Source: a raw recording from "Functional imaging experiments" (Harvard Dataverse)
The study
The authors use two-photon imaging of one mushroom body output neuron type per fly (MBON03, MBON04 or MBON22) in 27 tethered adult Drosophila, single- or group-housed, in five 5-min trials: alone, then before, during, 1 h after and 2 h after a second fly enters the arena.

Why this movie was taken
It is trial 4 of 5 from one female, inferred from the label "iso" to be single-housed, head-fixed on an air-supported ball; the second fly entered 1 h earlier and is still present. The fly's alone trial is its control. Neurites of MBON03 (MBON-beta'2mp) are shown in three panels of one field: top, GCaMP6s (green, calcium); middle, GCaMP6s dF/F, black (0 or less) to pale yellow (2.5 or more), F0 being each pixel's 20th percentile in this movie; bottom, tdTomato (magenta, calcium-insensitive). Single plane, 0.311 µm/pixel, orientation unknown; 300 frames, 1.00 s apart, each the mean of 8 raw frames, aligned on tdTomato and smoothed. Focal drift, deformation and bleaching are uncorrected, so changes shared with tdTomato may not be calcium. There is no timed stimulus; walking and encounters are not shown. The authors excluded the first minute from analysis. The recording was not chosen for its content and may be uneventful.

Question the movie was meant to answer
Does GCaMP6s fluorescence in MBON03 neurites change during this trial, when and where, and is any change independent of tdTomato?

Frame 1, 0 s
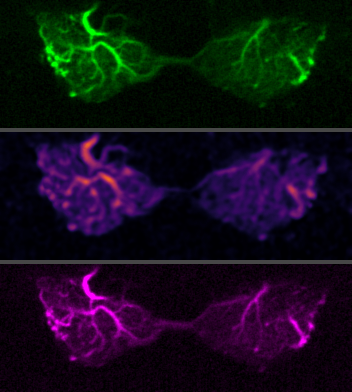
MBON03 is a mushroom body output neuron, known from other work to be glutamatergic with one cell per hemisphere; each cell's dendrites sample Kenyon cell axons in the contralateral β'2 medial-posterior zone, and its main axon ends in the crepine and superior medial protocerebrum (PMC4273437). Dopamine adjusts the synapses it samples, and it passes the weighted result downstream. Here two arbors, each with thick trunks, fine branches and bouton-like swellings at the outer margin, are joined by a thin commissural bundle, which probably carries processes crossing between the hemispheres. One plane cannot establish which branches are dendritic or axonal. The trial asks whether this output pathway changes its activity in an apparently single-housed female after an hour with another fly; a social effect would need her alone trial for comparison.

The neurites begin above their own low-fluorescence reference. GCaMP dF/F is highest, roughly 1.5, in the thick trunk and main branches of one arbor and in a short lateral segment of the other, but weaker through the fine branches and near zero in the commissure. This probably means calcium is already raised as the recording opens, with Kenyon cell drive or a behavioural state as possible causes. tdTomato fills the same main branches, showing where the membrane and cytoplasm lie, but one frame cannot tell whether it too starts high through bleaching or focus, and this falls in the minute the authors excluded.

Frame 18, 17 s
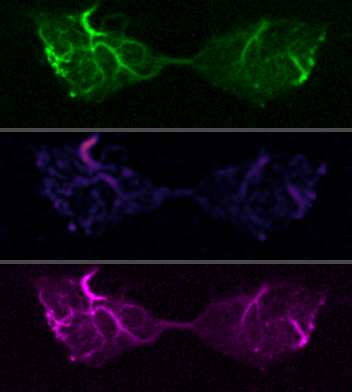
MBON03's calcium appears to peak within the first seconds and then subside through both arbors. The ratio of GCaMP6s to tdTomato in the fine branches is highest at about 1 s, slips slowly until 13 s, and then drops faster, ending about a quarter lower at 17 s, while tdTomato there loses less than a tenth. A fall in GCaMP6s without a matching loss of tdTomato fits declining calcium, probably from weaker Kenyon cell drive or a settling behavioural state. But the same fly's other four trials, including the one alone, also open with a brief peak and then fall, so a response to the onset of laser scanning could contribute. Because both arbors fall together, a shared input or coordinated activity on the two sides is plausible.

The commissure behaves differently at first: its GCaMP6s rises by about 45% between 0 and 4 s while its tdTomato stays level, so calcium there probably climbs a few seconds after the arbors, and its darkness at 0 s was not merely focus.

The brief surge at 14 s in the trunk and main branches is less convincing, because their tdTomato strengthens too, so the tissue probably shifted through the focal plane. The trunk alone remains clearly raised at 17 s.

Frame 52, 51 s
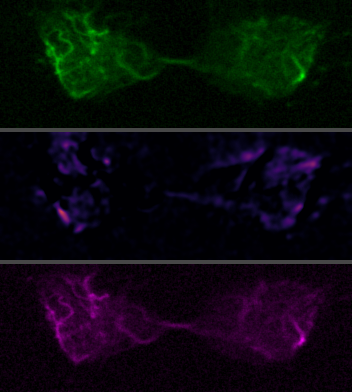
MBON03's calcium probably sinks to a low point at 28-32 s and then recovers abruptly across both arbors. Between 32 and 34 s the GCaMP6s:tdTomato ratio jumps by about half in the fine branches of the arbor without the thick trunk and by nearly a third in the other arbor and the commissure. The plane shifts slightly at 34-35 s, but the rise is not a focus effect: by 36 s tdTomato matches its 31 s pattern within 5%, yet GCaMP6s is 30-50% higher in both arbors and in the commissure. The ratio dips briefly at 38 s and climbs again at 39 s as the brain shifts once more, then stays raised. This recovery argues against bleaching as the main cause of the earlier fall and fits shared Kenyon cell drive or a changing behavioural state, although neither is measured. A rise that arrives with a brain movement might accompany a bout of fly activity.

The trunk's dF/F instead fades and returns at 45 s with its tdTomato, so its absolute level is set largely by focus.

At 51 s, tdTomato shows the main branches dimmed or lost and other processes appearing in both arbors. The tissue has probably moved through the plane, so the new patchy hotspots and dark gaps cannot be read as local calcium; averaged over each arbor, the ratio remains raised.

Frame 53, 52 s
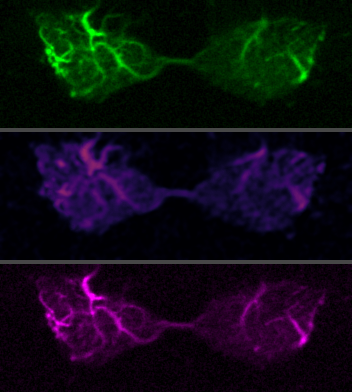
MBON03 itself probably changed little in this second; the brain has moved back toward its earlier position. The tdTomato in the thick trunk and main branches returns together with their GCaMP6s, and the isolated hotspots of 51 s vanish, which supports reading them as displacement. A shift that reverses this fast fits a brief movement of the fly or brain, perhaps muscle contraction, better than slow focal drift, though behaviour is not shown.

With the neurites back in view, dF/F is modest and fairly even through the fine branches of both arbors and along the commissure. Their tdTomato also strengthens from 51 s, so the brighter dF/F is mostly restored focus; the GCaMP6s:tdTomato ratio in both arbors and the commissure is almost level across the two frames and clearly above its 28-32 s low. This probably means the calcium recovery that began at 33-34 s outlasted the movement, again consistent with shared input or activity across both arbors. The higher dF/F in the trunk, main branches and lateral segment follows bright tdTomato, so it cannot be taken as stronger local calcium.

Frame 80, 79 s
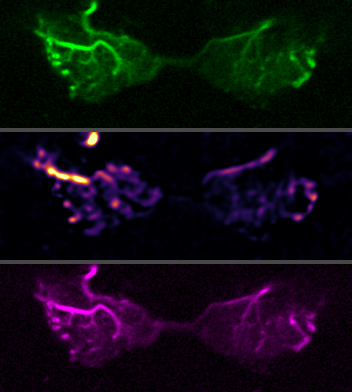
MBON03's calcium probably stays raised, reaches a maximum at 66-69 s and then falls across both arbors. The clearest evidence is the fine neuropil of the arbor without the thick trunk: its GCaMP6s:tdTomato ratio edges up to 67-69 s, drops by about a fifth between 69 and 74 s and by nearly a third by 79 s, with a much smaller loss of tdTomato. The other arbor's fine branches fall too, and so does the commissure, about a second or two later; the commissure's tdTomato also dims, so only part of its dF/F loss is calcium. A shared decline fits weaker Kenyon cell drive or a changing behavioural state, and it falls after the excluded first minute.

The intense dF/F in the trunk, the long main branch and the marginal swellings is not good evidence for local calcium. Their tdTomato comes into view with it, eases back at 66 s and advances again, so the brain is probably drifting slowly through the plane, unlike the abrupt shift at 51 s.

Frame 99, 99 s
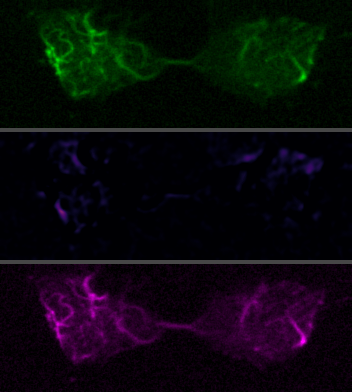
MBON03's calcium probably continues to fall across both arbors until 96 s, more steeply up to about 85 s and then slowly. The fine neuropil of the arbor without the thick trunk loses nearly all its remaining dF/F, and the other arbor's fine branches fade too, while tdTomato holds almost the same pattern and strength. The trunk, main branch and lateral segment also dim in GCaMP6s with steady tdTomato. Their absolute dF/F remains inflated by focus, but this decline in them is better evidence for calcium than their earlier surges. Weakening Kenyon cell drive or a changing behavioural state would fit, with some GCaMP6s bleaching possible.

By 99 s the brain has shifted through the plane: both channels lose the trunk and main branches, other processes appear, and tdTomato in the commissure sharpens. The near-black dF/F therefore cannot be read as a calcium drop. Set against tdTomato, GCaMP6s in the trunkless arbor's fine neuropil is in fact already about 30% higher than at 98 s, so calcium may be starting to rise as the brain moves.

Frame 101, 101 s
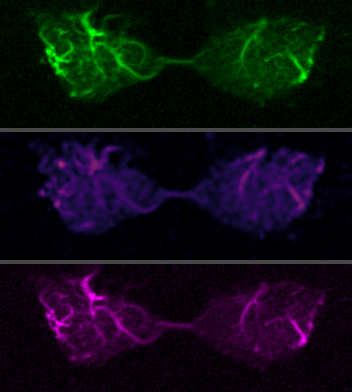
MBON03's calcium probably rises quickly across both arbors as the brain returns toward its earlier position. Diffuse dF/F appears at 100 s and by 101 s fills the fine neuropil of both arbors and the commissure. Part of this is restored focus, because tdTomato in the trunkless arbor and commissure strengthens by roughly 10% from 98 to 101 s. But the GCaMP6s:tdTomato ratio climbs far more, by about 80% in that arbor and by about half in the other arbor and the commissure, and the two arbors climb together. GCaMP6s can rise this fast, and the spread suggests a shared depolarisation or Kenyon cell input. Because the rise coincides with brain movement, as it did at 33-34 s, a bout of fly activity might drive both, but behaviour is not shown and a residual focus artefact remains possible.

The trunk, main branches and lateral segment gain tdTomato too, so their peaks overstate local calcium. The arbor without the trunk appears to brighten first in dF/F, but the ratios give no clear lead, so this reflects uneven displacement more than a spreading signal.

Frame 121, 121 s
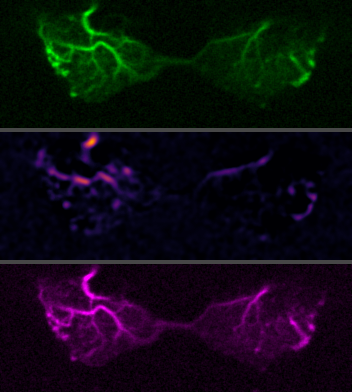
MBON03's calcium probably peaks at 102-103 s and then declines in steps across both arbors over about 20 s, back to its low level by 122 s. The GCaMP6s:tdTomato ratio in the fine neuropil eases by 109 s, partly recovers at 110-112 s, has lost about half of its rise by about 115 s in both arbors, steadies near 118 s and then falls quickly to 122 s. Between 119 and 123 s GCaMP6s drops by nearly a fifth in both arbors and the commissure while tdTomato keeps nearly the same pattern and strength, so this last fall fits a real calcium decline and is too fast for bleaching. It also supports calcium contributing to the rise at 100-101 s.

GCaMP6s normally decays within seconds, so a decline this slow and uneven suggests continued but waning input, probably from Kenyon cells or a fading behavioural state, perhaps as several overlapping pulses.

By 104 s the long main branches and marginal swellings have moved into the plane with their tdTomato, so their high dF/F is inflated; their dimming at 121 s is more credible. The brief softening at 111 s and the commissure's early fading include displacement.

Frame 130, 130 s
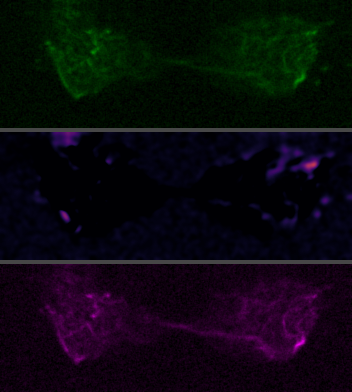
MBON03's calcium probably stays low through 125 s. The fine neuropil keeps almost none of the dF/F it lost by 121 s, and the trunk and main branches fade only slightly while tdTomato holds steady. The absence of any rebound suggests that the input behind the 101-118 s elevation, perhaps Kenyon cell drive, has not returned.

From 127 s the brain moves through the plane, in steps at first and then sharply at 130 s. Both channels lose the main branches and then the trunk, while other fine processes and a longer stretch of the commissure come into view. The dF/F collapse at 127-129 s therefore cannot be read as MBON03 switching off, although low calcium may contribute, since tdTomato in the fine neuropil weakens only modestly. The new dF/F patches at 130 s, in the arbor without the trunk and where the trunk had been, are probably displaced processes lying over pixels with a low reference. Fly movement could cause such a shift, but behaviour is not shown.

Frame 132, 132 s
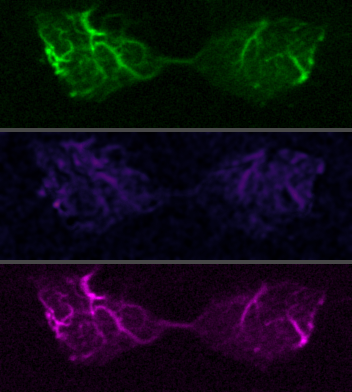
MBON03's calcium probably rises quickly across both arbors as the brain returns toward its earlier position. At 131 s, tdTomato shows the trunk, main branches and shorter commissure back in view, and diffuse dF/F already fills the fine neuropil of the arbor without the trunk; by 132 s it spreads through the other arbor. The dF/F looks modest, but against tdTomato the change is large: from 130 to 131 s the ratio gains about 30-40% in both arbors, and it holds at 132 s. GCaMP6s is also above its 121-125 s level, and the fine-neuropil tdTomato is not, so restored focus does not explain the rise. The commissure joins in, its ratio about a quarter higher by 132 s although its dF/F looks faint. Renewed Kenyon cell input would fit.

As at 33-34 and 100-101 s, a probable rise accompanies a brain movement. A bout of fly activity might drive both, but a repeated focus artefact remains possible. The arbors' staggered dF/F probably reflects uneven realignment, since dark gaps persist around the trunk at 131 s and the ratio rises in both arbors together. Most of the isolated patches from 130 s fade, supporting displacement as their cause.

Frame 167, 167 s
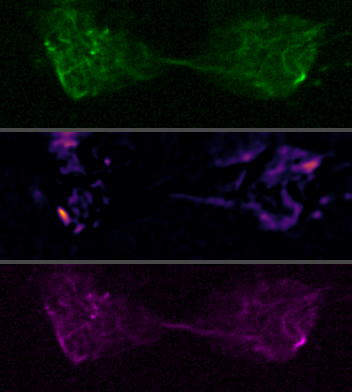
MBON03's calcium probably fluctuates across both arbors over several seconds, by about a tenth to a fifth, without returning to the lows of 97 or 125 s. Fine-neuropil dF/F is higher at 138 s, low and patchy at 144 s, partly recovered at 149 s, raised again at 155 s and low by 161 s. The clearest step is the last: diffuse dF/F in the arbor without the trunk nearly disappears between 155 and 161 s, while tdTomato keeps almost the same pattern and strength. Bleaching cannot explain such repeated reversals, whereas intermittent Kenyon cell drive or changing behaviour could. The rise at 155 s comes without a large displacement in these frames, so brain movement is not needed for every rise.

The trunk and main branches stay bright at 144 and 161 s, when the fine neuropil is low, because focus inflates their dF/F. By 167 s the brain has shifted sharply: the trunk's tdTomato is lost and a longer stretch of commissure appears, so the new hotspots and dark gaps probably reflect displaced processes. Calcium probably rises under this shift, because the ratio of GCaMP6s to tdTomato gains about a quarter in both arbors between 165 and 167 s.

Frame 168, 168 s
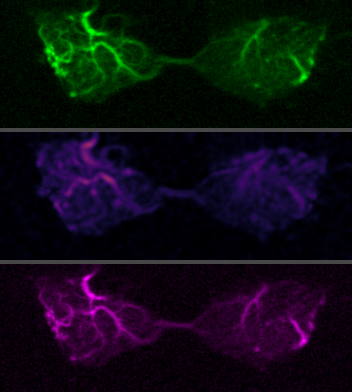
MBON03's calcium is probably higher across both arbors than at 161 s, as the brain snaps back toward its earlier position. tdTomato shows the trunk, main branches and marginal swellings back in view, and the isolated hotspots of 167 s vanish, supporting displacement as their cause. With the familiar processes realigned, low but even dF/F fills the fine neuropil of both arbors and the commissure, where at 161 s the trunkless arbor had little. In that arbor the fine-neuropil tdTomato is no stronger than at 167 s, so restored focus alone does not easily explain this. The higher dF/F in the trunk and main branches partly follows their tdTomato, but their GCaMP6s:tdTomato ratio is also about a fifth above that at 161 s, so some of it is probably calcium.

As at 33-34, 100-101 and 131-132 s, the probable rise accompanies an abrupt brain movement, which restores weight to that link despite the exception at 155 s. A bout of fly activity could drive both, perhaps through Kenyon cells, but behaviour is not shown, and a repeated realignment artefact remains possible.

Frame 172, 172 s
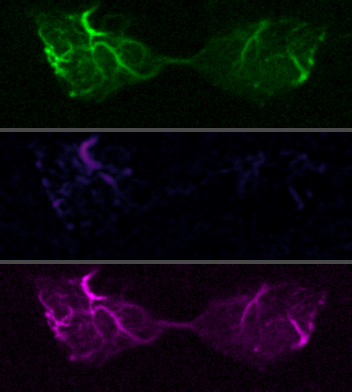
MBON03's calcium probably falls across both arbors within four seconds, ending the brief elevation seen at 168 s. The fine neuropil of the arbor without the trunk loses its diffuse dF/F steadily from 169 s, and by 172 s both arbors and the commissure are close to their reference. tdTomato in the trunkless arbor's fine neuropil and in the commissure is nearly as strong at 172 s as at 168 s, while the GCaMP6s:tdTomato ratio falls by about a fifth to a quarter, so displacement or bleaching explains this poorly. The speed fits GCaMP6s decay after input, perhaps from Kenyon cells, has weakened. It also supports calcium contributing to the 168 s rise, this time as a short transient, unlike the slow decline from 102 to 122 s.

The surge in the trunk and main branches at 169-170 s is mostly focus, because their tdTomato strengthens too and the neuropil is already fading. The trunk ends with similar tdTomato but lower dF/F than at 168 s, which fits a calcium fall there as well.

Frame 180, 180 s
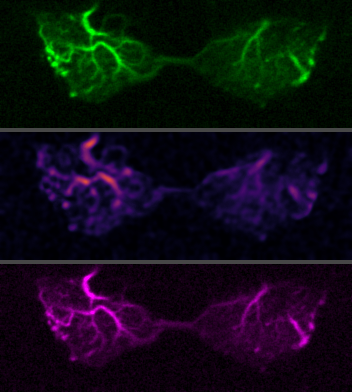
MBON03's calcium probably stays low until 176 s, then rises across both arbors at 177-178 s and remains raised at 180 s. The brain shifts abruptly through the plane twice, at 173 and 177 s, with tdTomato losing much of the trunk and main branches each time, and the two shifts differ usefully. The first brings no rise: at 175 s the main branches and marginal swellings regain high dF/F with their tdTomato, but the trunkless arbor stays patchy and the commissure almost dark. With the second, the GCaMP6s:tdTomato ratio climbs by over 40% in the trunkless arbor within two seconds and by less in the other arbor. At 180 s tdTomato has nearly the same pattern and strength as at 175 s, yet diffuse dF/F now fills both arbors' fine neuropil and reaches the commissure.

Realignment alone therefore does not produce the diffuse signal, which strengthens the case for calcium in the earlier rises at 100-101, 131-132 and 168 s. Nor does every brain movement bring a lasting rise. Renewed Kenyon cell drive or a particular behavioural state could supply it, though neither is measured. The main branches' peaks still mostly reflect focus, since they were nearly as high at 175 s.

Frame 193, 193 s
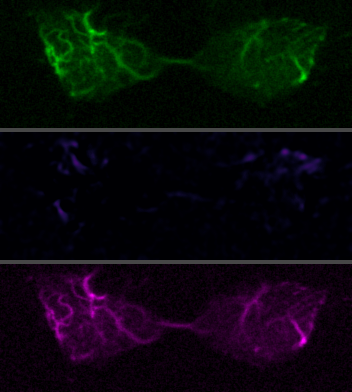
MBON03's calcium probably dips and rebounds across both arbors within about four seconds, then declines again. Diffuse dF/F in the fine neuropil and commissure is nearly gone at 182 s but fills both by 184 s, while tdTomato keeps almost the same pattern and strength. This is among the movie's cleanest evidence for a calcium rise independent of tdTomato. It comes without a large displacement in these frames, so abrupt brain movement is not required for such rises. The 180 s elevation was therefore a short transient, and pulsed Kenyon cell drive or changing behaviour could produce both.

The signal persists at 187 s, then the trunkless arbor's neuropil fades through 191 s with little tdTomato change, consistent with input weakening. The trunk's dF/F peaks meanwhile, at 189 s, but the plane's slow drift probably inflates it.

At 193 s, tdTomato dims in the trunk and main branches and reveals other curled processes. The near-total dF/F loss thus mostly reflects displacement, although already falling calcium may contribute.

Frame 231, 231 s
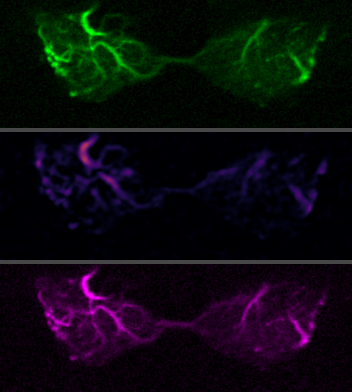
MBON03's calcium probably sinks to one of its clearest lows at 218 s and then recovers within about five seconds across both arbors. Diffuse dF/F is back by 194-195 s, first in the arbor without the trunk, and is present in both arbors at 199 s. It weakens by 206 s, after another abrupt shift at 203-204 s that brings no lasting rise. From 209 s it falls steadily, nearly vanishing from the trunkless arbor by 212 s and from both at 218 s, while tdTomato keeps almost the same pattern and loses only about 6%. Even the trunk and main branches lose most of their dF/F by 218 s, so focus alone does not set their signal. Waning Kenyon cell drive or a changing behavioural state could produce this slower decline.

At 219-220 s the brain shifts sharply, and the GCaMP6s:tdTomato ratio then climbs by over 60% in the trunkless arbor and over 40% in the other by 223 s. The patches at 219-222 s mostly reflect displacement, but the rise does not: at 230 s the plane resembles that of 218 s and tdTomato is equal, yet GCaMP6s is about 45-50% higher in the fine neuropil of both arbors, the commissure and the main branches alike. Calcium has eased a little by 231 s. The return of input with an abrupt brain movement repeats the pattern of 100-101, 131-132 and 177-178 s.

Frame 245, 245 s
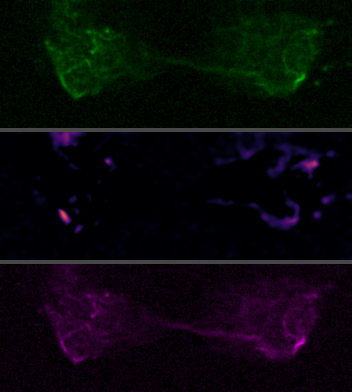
MBON03's calcium probably rises across both arbors at 233-234 s, then declines over about ten seconds. The rise comes with a brain shift at 232-233 s: the GCaMP6s:tdTomato ratio gains about a fifth between 232 and 234 s in both arbors and the commissure, and diffuse dF/F already spreads through the trunkless arbor at 234 s. At 238 s tdTomato has nearly the same pattern and strength as at 231 s, and diffuse dF/F fills the fine neuropil, most evenly in the arbor without the trunk. It thins by 240 s and is almost gone there at 243 s, with the commissure fading too, while tdTomato stays steady. The other arbor's ratio holds longer, falling only at 243-244 s. This again fits a short pulse of shared input, perhaps Kenyon cell drive, and fly movement might accompany it, though behaviour is not shown.

The trunk's dF/F is no higher at 238 s than at 231 s and persists at 243 s while the neuropil empties, so in absolute terms it remains a poor guide to this pulse.

At 245 s the brain shifts strongly: both channels lose the trunk and main branches, and a longer, oblique commissure appears. The dark neuropil and isolated patches therefore cannot be read as local calcium.

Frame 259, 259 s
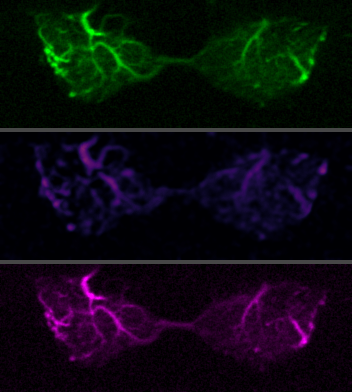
MBON03's calcium probably rises as the brain returns from its 245 s shift, falls to a low at 250 s, and then recovers across both arbors in two short pulses. The brain moves back and forth between nearby positions, so the safest evidence is at matched planes. At 250 and 259 s, tdTomato has nearly the same pattern and strength, yet GCaMP6s gains 35-45% in the fine neuropil of the two arbors and about a quarter in the commissure and main branches. The rise in the trunk and main branches is credible as calcium because their tdTomato is matched.

The GCaMP6s:tdTomato ratio first peaks at 252-253 s, dips at 255-256 s and peaks again at 257-259 s, the second time with another plane shift, so the patchy dF/F at 257 s partly hides a real rise. The earlier fall is also probably real: between 247 and 250 s GCaMP6s in the trunkless arbor drops by almost a third while tdTomato loses only about 7%. Pulsed Kenyon cell drive or a behavioural state could supply these recoveries.

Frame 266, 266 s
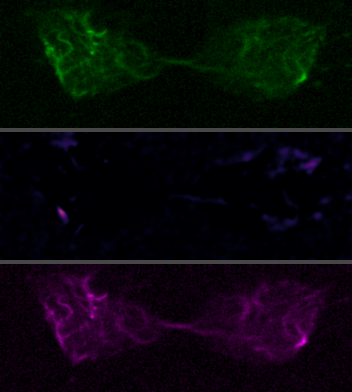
MBON03's calcium probably falls across both arbors within about four seconds, ending the recovery seen at 259 s. Diffuse dF/F in the fine neuropil of the arbor without the trunk thins slightly by 261 s, turns patchy by 263 s and is almost gone at 264 s. The other arbor's fine branches and the commissure fade with it, while tdTomato keeps nearly the same pattern and strength. This is too fast for bleaching and fits GCaMP6s decay as a shared input, perhaps Kenyon cell drive, weakens, making the 259 s rise another short pulse.

The trunk and main branches peak briefly at 260 s without a matching neuropil rise, so a small focus change probably contributes. Their further collapse at 265 s is less secure, because the trunk's tdTomato already thins as the brain begins to move. By 266 s the plane has shifted sharply: tdTomato loses most of the trunk and main branches and reveals curled processes and a longer commissure, so the remaining patches and dark areas cannot be read as local calcium.

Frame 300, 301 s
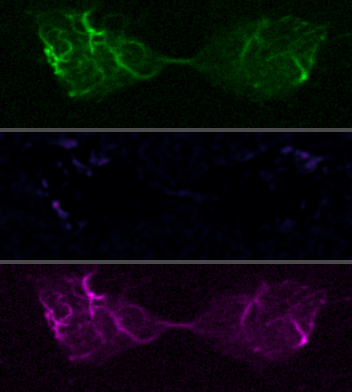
MBON03's calcium probably sinks to a low near 272-275 s, rises in both arbors, sinks again and rises once more before the recording ends. The tissue moves between nearby planes, so matched frames are the safest evidence. Between 275 and 278 s, as the brain shifts, the GCaMP6s:tdTomato ratio gains about a third in each arbor, and the rise lasts until 284 s. At 271 and 280 s tdTomato differs by less than 10%, yet GCaMP6s is 33-38% higher in both arbors and in the commissure, so the rise is shared; the dark dF/F in the arbor with the thick trunk at 283-284 s is mostly displacement. The marginal patches at 266 and 277 s are displacement too.

From 285 s the ratio declines in both arbors to a low at 294 s. The brain shifts sharply at 295-296 s, and calcium probably rises with it: the ratio gains half in the trunkless arbor and about 30% in the other by 298 s, with faint diffuse dF/F back in both at 297-298 s. This fades by 301 s. Brief input, perhaps from Kenyon cells, or bouts of fly activity would fit. The dim dF/F late in the trial partly reflects slow loss of both labels from the plane, not only low calcium.

Across the trial, MBON03 probably shows repeated, mostly bilateral calcium rises independent of tdTomato.

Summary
MBON03 is known from other work to read Kenyon cell output in the contralateral β'2mp (PMC4273437), where dopamine adjusts its input synapses, and to send the weighted result downstream. Two arbors joined by a commissure are visible here; one plane cannot separate dendrite from axon.

Its calcium probably rose and fell repeatedly in both arbors together. It declined from the opening to a low at 28-32 s, jumped at 33-34 s, peaked at 66-69 s and sank until 96 s. A fast rise at 99-102 s decayed in steps by 122 s. Further rises began at 131, 166-168, 177-178, 183-185, 219-223, 233-234, 246, 251-253, 257-258, 276-278 and 296-298 s, with smaller ones near 138, 155 and 194 s and lows including 173-176, 218, 250, 274 and 294 s. The lows did not deepen over the trial, which argues against bleaching.

Shared Kenyon cell drive, changing inhibition or behavioural state could produce this, but none was measured. The brain also repeatedly moved through the plane, as at 99, 167 and 220 s.

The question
Yes, with limits. GCaMP6s changed repeatedly by up to about 80% relative to tdTomato, and the main changes persist when only frames with matching tdTomato patterns are compared: rises of roughly 30-50% or more across 31-36, 126-134, 218-230, 250-259 and 271-280 s, and falls at 119-123 and 198-218 s. Both arbors and the commissure took part. The fine neuropil of the arbor without the thick trunk showed the largest changes; the thick branches followed once divided by tdTomato.

Many hotspots were not independent of tdTomato. The trunk, main branches and swellings often brightened with focus, and the patches at 51, 99, 167, 193 and 245 s mostly reflect displacement. The opening decline recurs in her other trials and may include a scan-onset effect.

Her alone trial shows bilateral fluctuations of similar size (after the first minute, trunkless-arbor ratio about 0.7-1.2 of its median in both). This comparison gives no sign of a social effect, but one fly cannot exclude one.

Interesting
Both arbors rose and fell together (correlation of their ratios about 0.93), as they did alone. If the arbors are dendrites, each belongs to a different cell, so the two neurons probably share input; alternatively each may reach both sides. Coordination is fairly certain, its cause unknown. Single-cell labelling and silencing one hemisphere's MBON03 would separate these.

Most large rises came with abrupt brain movements: in the trunkless arbor 12 of 14 fell within 2 s of one, where about 41% would by chance. The alone trial shows the same tendency. MBON03 may be recruited during activity bouts; dopamine neurons of the mushroom body are known to follow walking (reviewed in PMC10168698). Confidence is moderate for the association and low for the cause: about half of the large movements brought no lasting rise, 155 and 184 s lacked one, and one-second frames cannot give the order. Aligning calcium with ball rotation and encounters would test this, with a calcium-insensitive green fluorophore as the artefact control.

Rises were fast, within one to four seconds, but decays ranged from about four seconds after 168 s to about 20 s after 102 s. Input duration may vary, or several pulses may merge. Simultaneous Kenyon cell imaging could tell these apart. So could silencing β'2mp dopamine neurons, or MBON11, which is known to synapse on MBON03's dendrite (PMC7909955).

